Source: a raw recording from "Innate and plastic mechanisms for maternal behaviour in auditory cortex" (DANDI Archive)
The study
Pups away from the nest emit ultrasonic distress calls, and virgin females can learn to retrieve them while co-housed with a mother and litter. The authors imaged calcium in excitatory or inhibitory auditory cortex neurons of female mice during pure tones, recorded pup calls, and calls morphed to be faster or slower, to ask what is innate and what depends on experience and oxytocin.

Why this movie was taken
It is one of many recordings, following mouse NV50 (C57BL/6 virgin) before, at and after first retrieval; this one is from 24 h after. Tempo-morphed pup calls (changed interval between syllables) were played; the session name suggests call 61f, listed as prototypical. Sound times are not stored. One grey panel: in vivo two-photon imaging of a calcium indicator (type not recorded) in excitatory neurons; a cell brightens as calcium rises with firing. 232 frames, about 0.26 s apart, 0 to 59.14 s, where 0 is the clip start, not the recording start (excerpt from raw frames 174-407 of 1220). Running mean of 3 frames (0.8 s), slight smoothing, fixed contrast, gamma 0.7; no motion or bleaching correction. Scale unknown; the picture may be rotated or mirrored. It was not chosen for its content and may be uneventful.

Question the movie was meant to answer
Does calcium in individual excitatory neurons change while morphed pup calls are played, and if so in which cells and when?

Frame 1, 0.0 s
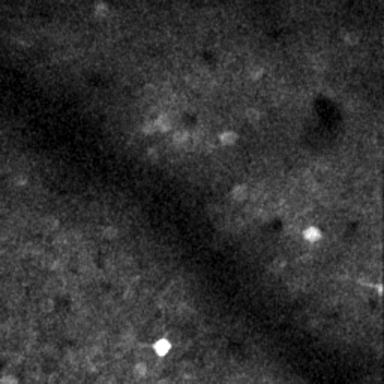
Excitatory neurons of the auditory cortex sit here in a mesh of their own dendrites and axons, in an awake-or-not state the record does not give, one day after this virgin female first retrieved pups. Sound reaches these cells through the thalamus and local connections. When a neuron spikes, voltage-gated channels admit calcium, which binds the indicator and brightens the cell within a fraction of a second, then fades more slowly as calcium is cleared. Pup calls with altered syllable intervals will test which cells respond and how tightly they are tuned to call rhythm.

At this moment most somata are only faintly brighter than the surrounding neuropil, as expected of sparsely firing cortex at low resting calcium. A loose group of moderately bright cells lies on one side of the broad dark band, which is probably a large blood vessel or the shadow of one above; the compact dark patch is probably another vessel. Two compact somata stand out, the brightest with short processes emerging from it. They may be firing, but heavy indicator expression or poor health with chronically high calcium would look the same; only brightening and decay over time can separate these. No sound response can be judged yet.

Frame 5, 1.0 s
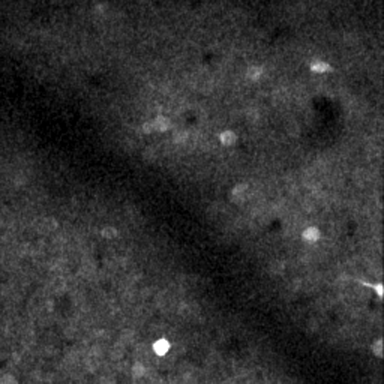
A few excitatory neurons probably begin to fire here while most of their neighbours stay quiet, the sparse pattern typical of upper auditory cortex. The best candidate lies beside the compact dark patch: its soma is lost in the neuropil until about 0.5 s, then brightens through 0.8 and 1.0 s, as if a few spikes were loading it with calcium. The neuron cut by the field's edge, with its dendrite-like process, brightens earlier, from about 0.3 s, and another soma farther along that edge appears by 0.8 s.

The second bright soma, beside the small dark patch, goes the other way. It loses about a third of its signal within the first second, so at least part of its early brightness was calcium from firing before the clip began.

Sideways movement cannot bring the edge cells into view, because the surrounding tissue stays in place. The fine texture does change a little and the processes of the brightest cell fade, so a slight change of depth may add to some of these rises. A later decay with neighbours steady would favour firing. The brightest neuron is still saturated, so its calcium cannot be read.

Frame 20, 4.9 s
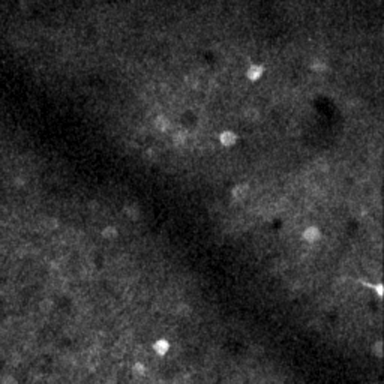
The neuron beside the compact dark patch probably fired a brief burst and is now clearing the calcium: its soma peaks near 1.5 s, then dims steadily, halving in about 1.3 s, until it is almost lost in the neuropil at 4.9 s. Quick loading followed by seconds of decay is what the earlier note asked for. It fits pumps and exchangers removing calcium, with the indicator's unbinding slowing the fall.

As that cell fades, its neighbour away from the patch builds slowly, then jumps from about 3.8 s and is strong by 4.1 to 4.9 s, so these neurons are not firing as one group. A third cell nearby dips around 2.3 s, then recovers and brightens.

Tissue movement is a weak explanation for these rises, because the surrounding texture and steady somata hardly change over the same seconds. The bright soma beside the small dark patch declines only slowly. The brightest neuron dims around 3.1 to 3.6 s and partly recovers by 4.4 s, and the edge neuron dips and reloads in the same few seconds, so their signals are not fixed. Without sound times, none of this can be called a call response.

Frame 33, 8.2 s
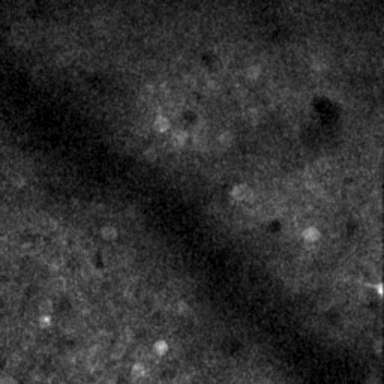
Two excitatory neurons near the large compact dark patch finish separate calcium transients and return almost to the neuropil level. Both were strong at 4.9 s. The one nearer the vessel-like band falls quickly and is faint by 6.7 s, while the other dims more gradually until 8.2 s. Nearby faint somata hold their level and the bright soma beside the small dark patch loses only about a quarter of its signal, so calcium clearance after a drop in firing explains these decays better than tissue movement or bleaching. This also makes focus drift a weaker explanation for the earlier rise in this group.

Across the band, the bright neuron stays high until about 6.7 s and then dims, so the cells do not decline in step. Two smaller sources flare, one that builds from 4.9 s, peaks near 5.9 s and is mostly gone by 6.7 s, and another across the band that starts near 7.9 s and is bright at 8.2 s. They are probably dendrites or somata cut near their edge. Staggered timing suggests sparse activity by individual cells; whether calls drove it remains unknown.

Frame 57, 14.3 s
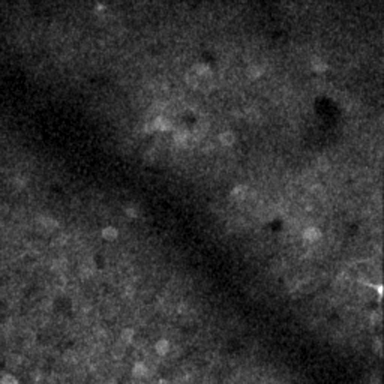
A neuron across the vessel-like band probably fires a fresh burst and then clears the calcium. Its soma jumps after 8.2 s, peaks near 9.0 s, is already falling at 10.2 s, and is dim by 12.3 s. Its close neighbour stays steady throughout, so this is best read as one cell's calcium transient. If this is the cell that dimmed after 6.7 s, it was reactivated within a few seconds. The small source that flared at 8.2 s is down to about a quarter of its peak at 9.2 s and gone by 9.7 s, although the tissue around it does not move; a thin structure clearing calcium quickly would fit.

The edge neuron then fires twice, with its process: it reloads sharply to a peak near 11.3 s and rises again near 13.3 s. The second soma along that edge peaks at 11.3 s too and takes seconds to fall, and a neuron beside the large compact dark patch brightens weakly around 11.0 s, so shared input is possible.

Between 13.3 and 14.3 s the tissue shifts slightly, and several faint somata near that patch and beside the band come up together, some as rings around dark nuclei. This joint sharpening may be refocusing rather than synchronous firing. A link to calls remains untestable.

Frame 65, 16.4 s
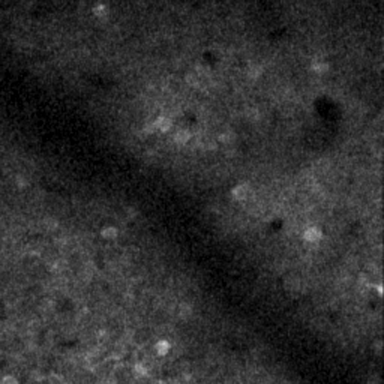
One excitatory neuron across the vessel-like band probably fires a short burst of spikes while the cells beside it stay quiet. Its soma is modest at 14.3 to 14.6 s, jumps by 15.1 s, stays high to about 15.6 s and then dims, though at 16.4 s it remains above its starting level. Fast calcium entry followed by slower clearance explains this asymmetry. Its nearest bright neighbour shows no matching jump, and the soma beside the small dark patch nearly holds its signal, so a whole-field shift is an unlikely cause. If this is the cell that peaked near 9 s, it has fired again about six seconds later, but two events cannot establish a rhythm or a link to calls.

A compact source at the far margin of the field, on the other side of the band, flares just before it, peaking near 14.8 s and fading over about two seconds. A ring-shaped soma across the band brightens weakly to 15.1 s as well. Both decays look like calcium clearance, so the cluster of weak rises around 14.3 s was probably not all refocusing.

Near 16 s the tissue shifts slightly again. Faint somata across the band fade and a ring-shaped soma near the large compact dark patch blurs, at least partly through this change of plane.

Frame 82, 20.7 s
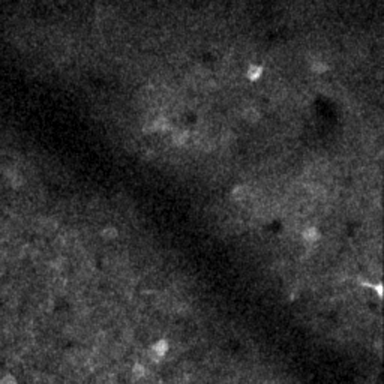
Two excitatory neurons on opposite sides of the vessel-like band probably fire strong bursts within about a second of each other, but their calcium follows different courses. The neuron across the band rises by 17.2 s, peaks near 17.7 s and falls quickly by 18.4 to 19.2 s. If it is the cell that peaked near 15.4 s, this is another, larger burst. By 20.2 s a fainter glow extends beyond one side of its soma, perhaps a second cell overlapping it. The other, near the large compact dark patch, is barely above neuropil at 17.4 s, bright by 18.2 s, loses almost half its signal by 19.7 s and reloads by 20.5 s. Two bursts in succession, rather than one slow decay, therefore keep it bright.

A soma beside it brightens more weakly at 18.4 to 19.2 s and then fades, and a small source near the band flares near 19.2 s. Shared input could explain the close timing, but so could chance, and a call response cannot be tested.

The edge neuron and its process more than triple between 20.0 and 20.7 s while the tissue moves little sideways. Firing is therefore likely there, although other fine processes appear too and a slight depth change may add.

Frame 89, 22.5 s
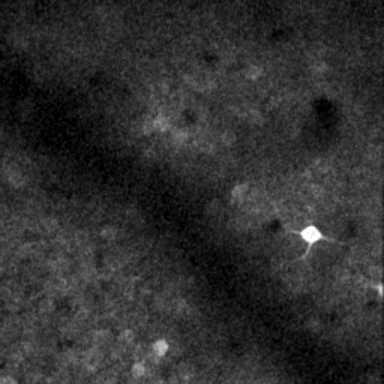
One excitatory neuron beside the small dark patch probably fires a strong burst, flooding its soma and dendrites with calcium. It stays modest through 22.0 s, rises by 22.3 s and saturates by 22.5 s as three processes emerge from the soma. In pyramidal neurons, spikes spread back into the dendrites and open voltage-gated calcium channels there, which would explain the joint brightening. Its bright neighbours show no comparable jump and the tissue around it stays in place, so refocusing can add little. Temporal averaging blurs the exact onset.

The neuron near the large compact dark patch instead clears its calcium, falling from strong at 20.7 s to barely above neuropil at 22.5 s, so its repeated firing has probably ended. Across the vessel-like band, the soma that burst near 17.7 s brightens again, more weakly, to a peak near 21.8 s and then dims; it is probably one cell firing repeatedly. The edge neuron and its process fade, mainly as expected of calcium clearance after their rise at 20.7 s. These staggered courses argue against a shared population burst, and a call response remains untestable.

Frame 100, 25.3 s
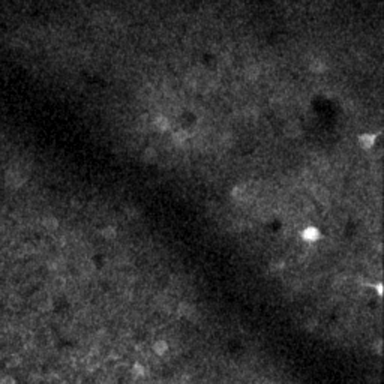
The neuron beside the small dark patch finishes its burst and begins clearing calcium. Its soma and dendrites are brightest near 23.0 s, when one process can be followed farthest. The soma stays saturated to about 24.3 s, hiding the start of its decay, and is smaller and dimmer by 25.3 s. Its dendrites are nearly lost by then; thin processes can clear calcium faster because they have more membrane per volume. However, they fade one by one, so a small focus change probably contributes.

Other neurons join at separate moments. A soma near the band on the same side emerges from about 22.8 s, peaks near 23.3 s and fades over the next seconds. A soma with a bright rim spot, near the end of the lower dendrite, starts at about 23.6 s, peaks at 24.1 s and falls by half within a second; its body and spot both brighten, so it is probably a neighbour firing briefly. Nothing here shows a synapse between them. One of the somata cut by the edge also peaks near 23.8 s.

Near the large compact dark patch, a neuron emerges at 24.1 s and brightens through 25.3 s, showing short processes. The edge neuron and its process brighten over the same period, so shared input or a focus shift could explain both. Across the vessel-like band, the brighter soma slowly dims, again out of step.

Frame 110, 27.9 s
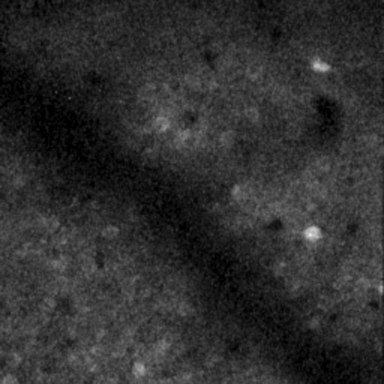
A neuron beside the large compact dark patch probably fires a strong burst and begins clearing calcium. Its soma is barely above the neuropil at 25.3 s, brightens through 25.9 and 26.1 s, is near-saturated by 26.6 s, then dims more slowly but remains bright at 27.9 s. Nearby neurons do not rise with it, so rapid calcium entry through spike-opened channels fits better than movement.

On another side of the patch, the neuron that emerged at 24.1 s holds its signal to about 26.1 s, then fades into the neuropil by 27.9 s. The edge neuron and its process decline over nearly the same period. Their shared rise and fall fits common input, but a focus shift remains possible.

The brightest neuron keeps clearing calcium and is no longer uniformly saturated at 27.9 s. Its lower dendrite faintly reappears at 25.9 to 26.6 s, so its loss at 25.3 s was probably partly movement. The staggered activity still cannot be tied to calls.

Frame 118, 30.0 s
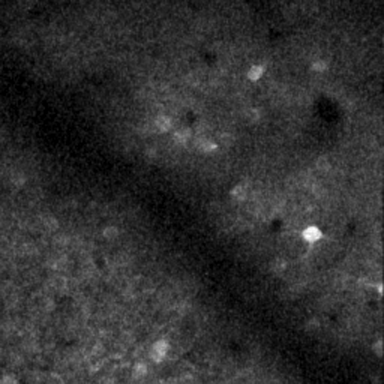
Several excitatory neurons probably fire within about a second and a half, the closest to a clustered episode so far, though they start one after another. A neuron some distance from the large compact dark patch jumps between 28.2 and 28.9 s, dips near 29.4 s and brightens again by 30.0 s, as if it fired twice. A compact source near the band rises from about 28.9 s and peaks near 29.7 s. Across the vessel-like band, a soma brightens from 29.2 s to 29.7 s, and by 30.0 s the glow has spread to one side of it, as if a second soma overlapping it has joined; the close bright neighbour hardly changes. The brightest neuron, which had been clearing calcium, reloads from about 29.2 s and is near saturation by 30.0 s with its lower dendrite visible again, so spikes have probably resumed.

The neuron that burst near 26.6 s continues to decay, so activity is not rising everywhere. Shared input could link the staggered onsets, but chance remains possible and a call response is untestable.

The dark patches change outline at about 28.7 s as two edge somata, a process and the cell with the rim spot appear, so a focus shift may contribute to the first rises. The later ones come after it and are better evidence of firing.

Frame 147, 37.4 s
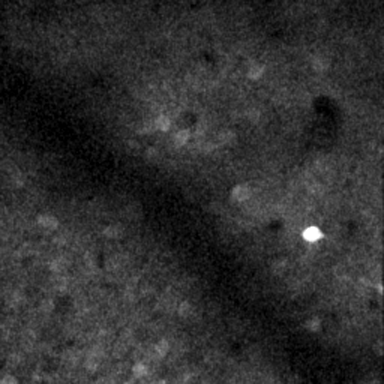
The brightest neuron probably keeps firing in repeated bursts while several other excitatory neurons finish theirs. Its soma peaks near 30.5 s, loses saturation by 32.5 s, jumps back to saturation by 33.3 s and stays near it to the end, with its processes strongest near 36.1 s and spreading on several sides. That pattern fits renewed spiking carrying calcium into the dendrites. By 37.4 s the soma is still saturated but its processes are nearly lost, so thin dendrites may be clearing first, or the focus has shifted slightly.

Two neurons near the large compact dark patch are bright together at 31.2 s, but the farther one falls sharply by 32.5 s while the nearer one peaks slightly later, near 31.7 s, and then fades over several seconds. Across the vessel-like band, the soma that rose near 29.2 s fires once more, peaking near 31.7 s, and then clears its calcium.

A compact source near the band flickers repeatedly and is strongest near 35.5 s, and a soma on the same side brightens near 34 and 36.6 s. A distant cell across the band flares briefly near 33.5 s, when the edge neuron and its process brighten too. Shared input could link the rises near 33.5 s, but so could chance, and a call response remains untestable.

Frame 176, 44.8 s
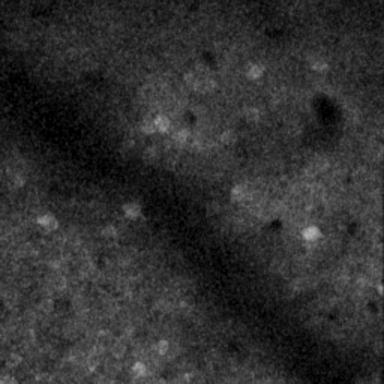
The brightest neuron stops its strong bursting and clears most of its calcium, which falls quickly until about 41 s and more slowly to about 43.5 s, with a small rebound near 44.3 s. The soma stays brighter than its neighbours, so sparse firing, high resting calcium or heavy indicator expression may set that floor. The long decline, with nearby somata fairly steady, shows that much of its earlier brightness was activity rather than a fixed signal.

Other neurons take turns. Near the large compact dark patch, one neuron fires by 38.1 s, with a process visible near it at 38.7 s, dims, and brightens again at 42.2 to 43.5 s. The edge neuron and its process flare at 38.4 s and fade by 42.2 s; fine structures appear elsewhere at 38.7 s, so focus may contribute. A compact source near the band flares near 40.2 s. Across the vessel-like band, a ring-shaped soma brightens at 38.7 to 39.9 s and then fades, its neighbour rises by 42.2 s, and a third, nearer the band, appears at about 44.5 s, probably firing. The staggered order favours sparse individual firing, with no testable call link.

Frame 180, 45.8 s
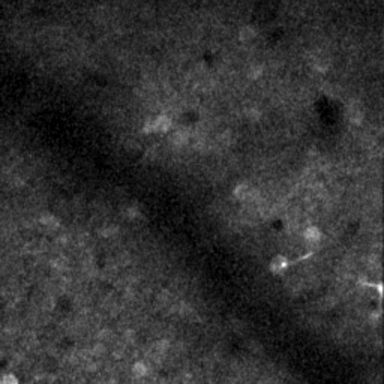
A ring-shaped neuron near the brightest one probably fires, just as the tissue makes a small shift. Its soma emerges at 45.3 s and is clear by 45.6 to 45.8 s, with an intense spot at its rim and a thin process. The soma itself doubles in brightness while the neuropil around it and a steady soma nearby hardly change, so a small depth change alone is a poor explanation. The same soma and spot brightened near 24.1 s and then decayed within seconds, as calcium does. The spot may be a dendrite leaving the soma nearly end-on, and the process its continuation, filled with calcium by the same spikes.

The edge neuron and its branches brighten at the same time, and a corner soma across the vessel-like band appears. The fine texture of the tissue does change from about 45 s, so refocusing probably contributes to these joint appearances and to the extra processes.

The somata beside the band and the cell near the large compact dark patch continue to fade. They had begun to dim at different moments between about 43 and 44.6 s, before the shift, so calcium clearance explains them. No call response can be inferred.

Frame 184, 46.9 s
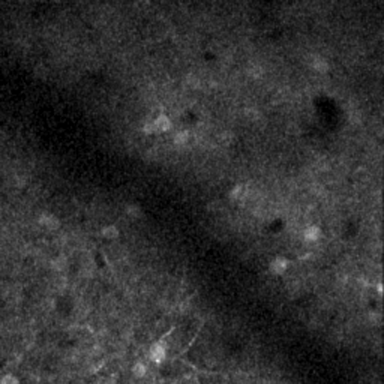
An excitatory neuron across the vessel-like band probably fires a burst that carries calcium into its dendrites, and it is probably not the cell that burst there earlier. Its soma is a faint blur until about 46.3 s, then brightens by 46.6 s and stands out at 46.9 s, with its centre displaced by about half a soma width from the earlier one, which stays dim. The two cell bodies seem to overlap in the image, perhaps at slightly different depths. A process runs from the active soma toward the band, and several thin segments appear around it at the same time. They may be its other dendrites, filled by back-propagating spikes, but most cannot be traced to the soma and some may belong to other cells.

The bright neighbour beside the pair stays nearly steady, which favours firing.

The ring-shaped cell loses much of its rim spot and process while the edge neuron fades. The tissue does not return to its position before 45 s, so calcium clearance after the joint rise at 45.8 s explains these losses better than a change of focus. A later decay of the new cell with its neighbour unchanged would support a burst.

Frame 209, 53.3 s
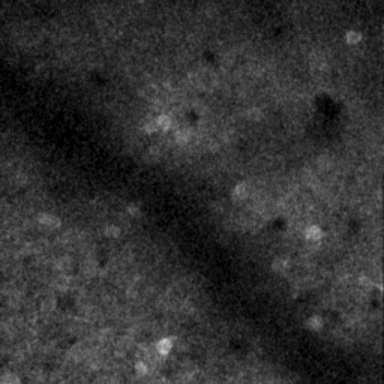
The displaced neuron across the vessel-like band did burst: its soma is strongest near 47.4 to 47.9 s, its processes are mostly gone by 48.9 s, and it then clears calcium, falling by half in about two seconds and levelling off near 51 to 52 s. The bright neighbour beside it and the overlapping soma that burst earlier in the clip both stay steady meanwhile, which is the test the last note set. At 53.3 s the overlapping soma takes over: the bright part moves back to its earlier place as that cell begins to load calcium.

Other neurons again take turns. A cell near the large compact dark patch flares near 49 s. Farther along the far side of the band, another rises near 48.4 s and again to a peak near 50.4 s, with a process briefly visible, and fades by 52.2 s. A soma beside the band's near side appears by 51.2 s and dims slowly.

A neuron beyond the large dark patch appears at 51.2 s, nearly vanishes and returns by 53.3 s. Its first flash comes while the tissue is still, so it probably reports brief firing, but its return coincides with a clear sideways shift from about 52.5 s. The ring-shaped cell fades gradually with a small rebound near 51 s, so calcium clearance looks likelier there. No call link is testable.

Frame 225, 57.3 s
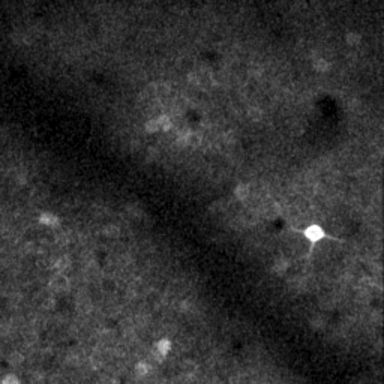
The brightest neuron, beside the small dark patch, fires another strong burst after more than ten quieter seconds. Its soma is modest at 56.6 s, then saturated by 57.3 s with three dendrites visible. The bright somata around it do not jump with it, so spike-driven calcium entry, probably spreading back into the dendrites, fits better than refocusing.

Across the vessel-like band, the soma that burst early in the clip fires again: it saturates by 54.0 s with short processes, stays high to about 55.3 s, then clears calcium while its bright neighbour changes little. The overlapping cell that was active near 47.5 s shows no such rise. The cell beyond the large dark patch also rises to 54.0 s and fades after 55.3 s, making firing likelier than movement. The edge neuron flares at 54.0 s too, but is nearly gone by 55.3 s. Shared input could link these rises, although the tissue was still shifting when they began.

The ring-shaped cell's rim spot and process return at 56.1 s alongside the corner soma, and decay soon after, as calcium would. A distant cell across the band brightens from about 56.3 s and peaks near 57.1 s. The tissue moves sideways again around then, so a change of plane may add to these. A call response remains untestable.

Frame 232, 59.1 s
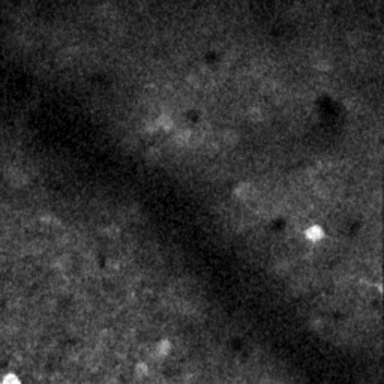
The brightest neuron's burst is ending and it begins clearing calcium. Its soma stays saturated to about 58.4 s, then dims and appears smaller by 59.1 s. Its three dendrites fade progressively from 57.9 s and are almost lost, as expected if thin processes clear faster than the soma, though focus may add to this.

The corner soma across the vessel-like band probably fires a strong burst just as the clip ends: it is dim near 58.4 s, climbs by 58.9 s and saturates at 59.1 s. Nearby somata do not rise with it, so firing fits better than the refocusing suspected earlier, though the field edge cuts this cell. The edge neuron and its process jump at 58.4 s, then fade. A fine process elsewhere appears only at that moment, so movement may contribute. Two other cells across the band dim meanwhile.

Individual neurons clearly change calcium in this clip, mostly at staggered times, but without sound times no change can be assigned to a call.

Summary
Auditory cortex excitatory neurons fire sparsely. Spikes open calcium channels, the indicator brightens quickly, and slower calcium clearance dims it, often by half in about one to two seconds. Here single neurons take turns while the neuropil and many somata change little. At 0.0 s the brightest soma lies across the vessel-like band. It is modest at 14.3 s and almost lost at 27.9 s, so its early brightness was probably activity. The same cell bursts near 9.0, 15.4, 17.7, 21.8, 29.7, 31.7 and 54 s beside a steady neighbour. The burst near 47.5 s belongs to a second soma that overlaps it in the image. The later notes use "brightest neuron" for a different cell, beside the small dark patch. That cell bursts at 22.5 s, reloads near 30 and 33 s, stays high until about 38 s, declines to about 43 s, and bursts again near 57.3 s. A cell near the large dark patch peaks at 1.5 and 26.6 s, and a corner soma saturates at 59.1 s. Tissue movement mixes with these signals, most clearly near 14, 45 and after 52.5 s.

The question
The movie answers this partly. Calcium in individual excitatory neurons does change. The clearest cases are the soma across the band (bright at 0.0 s, dim at 14.3 and 27.9 s, saturated at 54 s), its overlapping partner (46.6 to 52 s), the neuron beside the small dark patch (22.0 to 23.0, 36.1 and 57.3 s), the cell near the large dark patch (25.3 to 27.9 s) and the corner soma (58.4 to 59.1 s). Steady neighbours favour firing over movement. The edge neuron and ring-shaped cell probably fire too, since they rise fast and decay over seconds, but movement adds to some of their rises. Whether calls drove any change is not answered: sound times are missing and spontaneous firing would look the same. Onsets are mostly staggered; the clearest cluster, near 14.3 s, comes with a tissue shift. Sparse activity would also fit a sound response, because in awake rat auditory cortex sounds typically drive high firing in under 5% of neurons at any instant (PMC2214813).

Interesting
1. Two somata across the band overlap in the image yet fire at different times: one near 0, 9, 15, 18 and 54 s, the other near 47.5 s. In another recording of this same field, the second again lights with the same dendrites while the first is quiet, so I am fairly sure they are two cells. A single region drawn around both would merge their responses to calls. A structural z-stack and separate motion-corrected traces aligned to sound times, plus silent trials, would test whether their call tuning differs.

2. The neuron beside the small dark patch shows dendrites during bursts, and they fade before its soma (23.0 to 25.3 s, 57.3 to 59.1 s). Thin processes may clear calcium faster. Confidence is moderate, because saturation hides the soma's early decay and focus shifts. Fast volumetric imaging at lower gain with a calcium-insensitive marker would separate these.

3. The ring-shaped cell shows an intense rim spot and thin process at 45.8 s, again at 56.1 s, and the spot already at 24.1 s. Soma, spot and process brighten together here and in another recording of this field, so the process is probably its own active dendrite; another cell's process crossing it is not excluded. Confidence is moderate. A structural z-stack would trace it; repeated imaging with a stable reference would distinguish calcium from depth.

